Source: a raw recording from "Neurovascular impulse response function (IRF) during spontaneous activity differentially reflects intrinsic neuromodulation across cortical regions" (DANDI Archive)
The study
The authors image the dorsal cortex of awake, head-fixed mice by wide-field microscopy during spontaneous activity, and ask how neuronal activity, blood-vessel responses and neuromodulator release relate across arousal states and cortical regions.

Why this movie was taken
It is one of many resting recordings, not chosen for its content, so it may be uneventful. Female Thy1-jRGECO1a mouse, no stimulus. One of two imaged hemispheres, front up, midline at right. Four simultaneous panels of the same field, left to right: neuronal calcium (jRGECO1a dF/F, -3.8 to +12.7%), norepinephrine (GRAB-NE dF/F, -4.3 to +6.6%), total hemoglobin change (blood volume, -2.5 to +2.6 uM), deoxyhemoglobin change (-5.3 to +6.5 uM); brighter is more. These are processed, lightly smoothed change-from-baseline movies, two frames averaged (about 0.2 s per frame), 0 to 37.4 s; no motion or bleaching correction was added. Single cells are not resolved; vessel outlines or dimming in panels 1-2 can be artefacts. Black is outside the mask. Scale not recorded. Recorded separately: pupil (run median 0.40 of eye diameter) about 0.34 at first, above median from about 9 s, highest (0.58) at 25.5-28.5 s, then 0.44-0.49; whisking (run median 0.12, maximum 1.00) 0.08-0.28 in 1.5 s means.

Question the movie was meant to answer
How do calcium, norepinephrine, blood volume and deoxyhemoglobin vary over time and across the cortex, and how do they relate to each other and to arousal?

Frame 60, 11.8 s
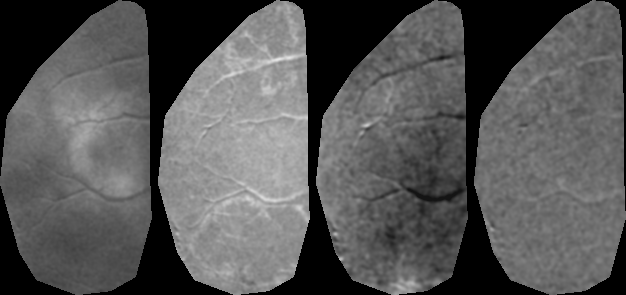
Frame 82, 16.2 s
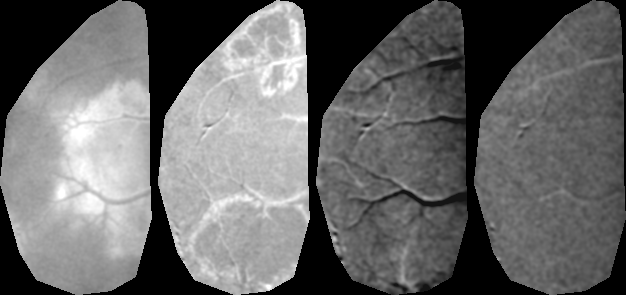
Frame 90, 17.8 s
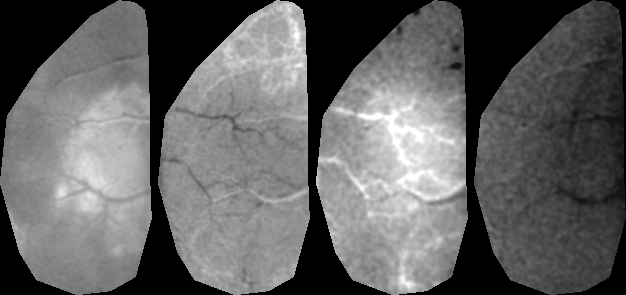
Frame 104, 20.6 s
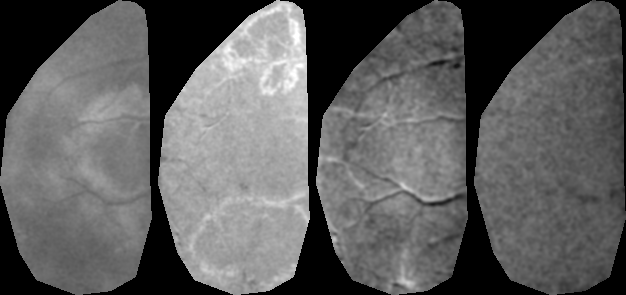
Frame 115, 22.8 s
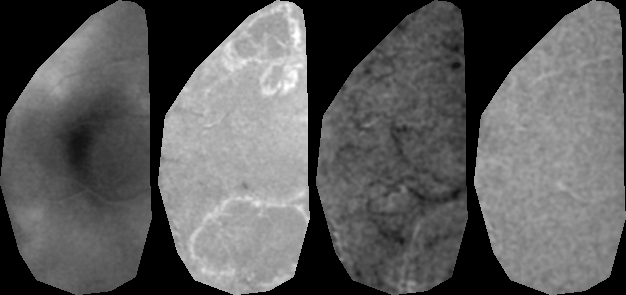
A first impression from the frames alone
A surface vessel changes polarity against the surrounding tissue between arousal phases and stays unfilled during the final hyperaemia. The frames show the posterior segment darker than tissue early (1.0 s, small pupil), brighter than tissue from about 10.6 to 22.8 s (wide pupil), then dark again by about 30.8-36.8 s. The segment anterior to the vein is dark from about 23.4 s, and by 35.2 s the two form one continuous dark line. At 36.8-37.4 s nearby arteries fill but this line remains darker than tissue. It is visible in frames with few paired motion edges (22.4, 34.0, 35.2 s), and no matching deoxyhemoglobin line is evident, so it is probably arterial. Inference: it may be a meningeal vessel or an anastomosis under different control from the pial arteries, opposing the tissue's blood volume, or an artery that constricts slowly as arousal declines. The notes mention only its darkening near 35 s.

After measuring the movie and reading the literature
A straight vessel stays low during brain hyperaemia
In one awake mouse, one straight vessel crossing the cortical veins slowly lost blood relative to the tissue beside it and did not fill when a nearby brain artery did, which fits a vessel in the brain's covering, although its depth and the cause were not tested.

What is missing comes first. Depth, which decides whether this is a dural or a pial vessel, was not measured; neither was heart rate, needed to exclude an aliased pulse. Arousal as the cause is untested, and the one repeat run of this hemisphere does not support it (r with pupil -0.05 and +0.20).

The line is seen in 2 of 2 movies of this hemisphere. It runs nearly straight over the cortex, crosses the large posterior vein, and has a narrow single ridge, not a paired motion edge. Its contrast varies three to six times more than control paths.

The claimed polarity change holds in 1 of 2 segments. The posterior part rises to +0.48 uM near 14 s and falls to -0.53 by 36 s; the anterior part only falls, to about -0.4. Sign is relative to a run baseline. Early darkness is one trough of a fast fluctuation averaging zero, and part of it may be motion. Late brightness, from about 19 s, is partly a neighbour or displacement.

In the final hyperaemia, 2 of 2 segments stay below flanking tissue while 1 of 2 pial arteries measured fills; the other, faint, does not change. The line's raw signal rises with tissue, so it does not oppose it.

A rhythm hints at separate control. Power at 0.30-0.45 Hz exceeds every null path in 4 of 6 line segments over two movies of one mouse; pial paths hold 5-15%. Against this, the lowest segments fail, the peak shifts between halves, and one posterior segment shows vein-motion frequency in its second half. Other mice show similar lines, but I chose those paths on the same map, so they are not independent.

Could processing have produced it? Smoothing of 1.5 pixels can merge vessels 2 pixels apart, which matters for the posterior polarity. Averaging two frames to 5 Hz could alias heartbeat or breathing into this band, but that should reach pial arteries too. The 37 s excerpt contains one slow excursion and was drawn where pupil varies most, so lagged correlations with pupil mean little. None of these easily makes the narrow line itself.

My best explanation is a dural, artery-like vessel with its own tone, about 0.5; arterial type rests on the lack of a clear deoxyhemoglobin line. A pial artery constricting under norepinephrine remains the main rival. The nearest paper I opened already shows meningeal blood volume not rising while cortex does, during locomotion, and dural vessels constricting while pial ones dilate is also known. What is left is one further example and a possible rhythm. The source article was not found; its record mentions neither.

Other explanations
1. Pial artery or anastomosis constricting under norepinephrine, about 0.3. For: branching vessels darken as arousal rises in rec_16124021; the record reports NE-associated vasoconstriction; one faint pial path also failed to fill. Against: straight course over the vein; different rhythm from the pial paths.
2. Brain displacement or focus change, about 0.15 for the whole effect, likelier for the early dark trough and the sideways drift in frames 96-122. For: strong vein edges at 0.47-0.65 Hz, 2 px offset, second-half posterior peak at 0.53 Hz. Against: monopole profile, 5-22% of variance explained.
3. Two adjacent vessels, one bright and one dark, about 0.35 as a contributor to the posterior polarity change. For: both visible in frames 118-122. Against: ridges coincide in frames 50-80.
4. Inert vessel over changing tissue, about 0.1. For: raw vessel and tissue correlate 0.86-0.96. Against: the vessel-minus-tissue slow term is far outside nulls.
5. Rhythm as an aliased heartbeat, about 0.2; cannot be tested without faster frames or heart rate. Against: absent from pial paths.
6. Vessel in regrown bone or scar: not excluded; the related method replaces skull with glass.

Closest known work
NEAREST: PMC11931294 (opened, passages): optical imaging in awake mice; meningeal-vein HbT falls at locomotion and does not exceed baseline while cortex rises. Same: HbT measure and failure of an overlying vessel to rise. Differs: veins, locomotion events, averaged.
PMC4181491 (opened): two-photon; most dural vessels constrict in locomotion (29 vessels, -11.2%) while all pial vessels dilate. Differs: diameters, running, no rhythm in the abstract.
PMC4188025 (opened, passages): mouse ear arteriole vasomotion up to 0.25 per s. Differs: ear, slower.
PMC12361817 (opened by keyword; abstract): awake brain vasomotion studied at 0.05-0.25 Hz.
PMC3938546 (not opened): meningeal and cortical vessels react oppositely to a drug in rats.
PMC11177117 (opened, passages): related imaging system with glass skull; no dural vessel in the passages read.
LEFT AS NEW: a single example without locomotion events being selected, and a possible faster rhythm of this vessel.

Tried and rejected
Lateral motion as the whole cause: monopole profile, 5-22% of variance. Pupil at zero lag: r -0.41 anterior, +0.11 posterior here; near zero in the repeat run. Lagged pupil correlation: discarded, one excursion. Travelling wave along the line: 30-40 degree lead of posterior blocks in the repeat run but incoherent here; not claimed. Rhythm as a fixed frequency: rejected; peaks in half-movies range from 0.13 to 0.59 Hz. Rhythm as a property of caudal vessels in general: rejected, because paths in other mice were chosen on the band map, and rec_16124040 path B had null paths as strong as the line. Earlier pial paths were copied between runs; retraced controls in the repeat run gave 14% and 15%; those in rec_16124021 and rec_16124028 had faint ridges (0.07, 0.04) and are weak controls.

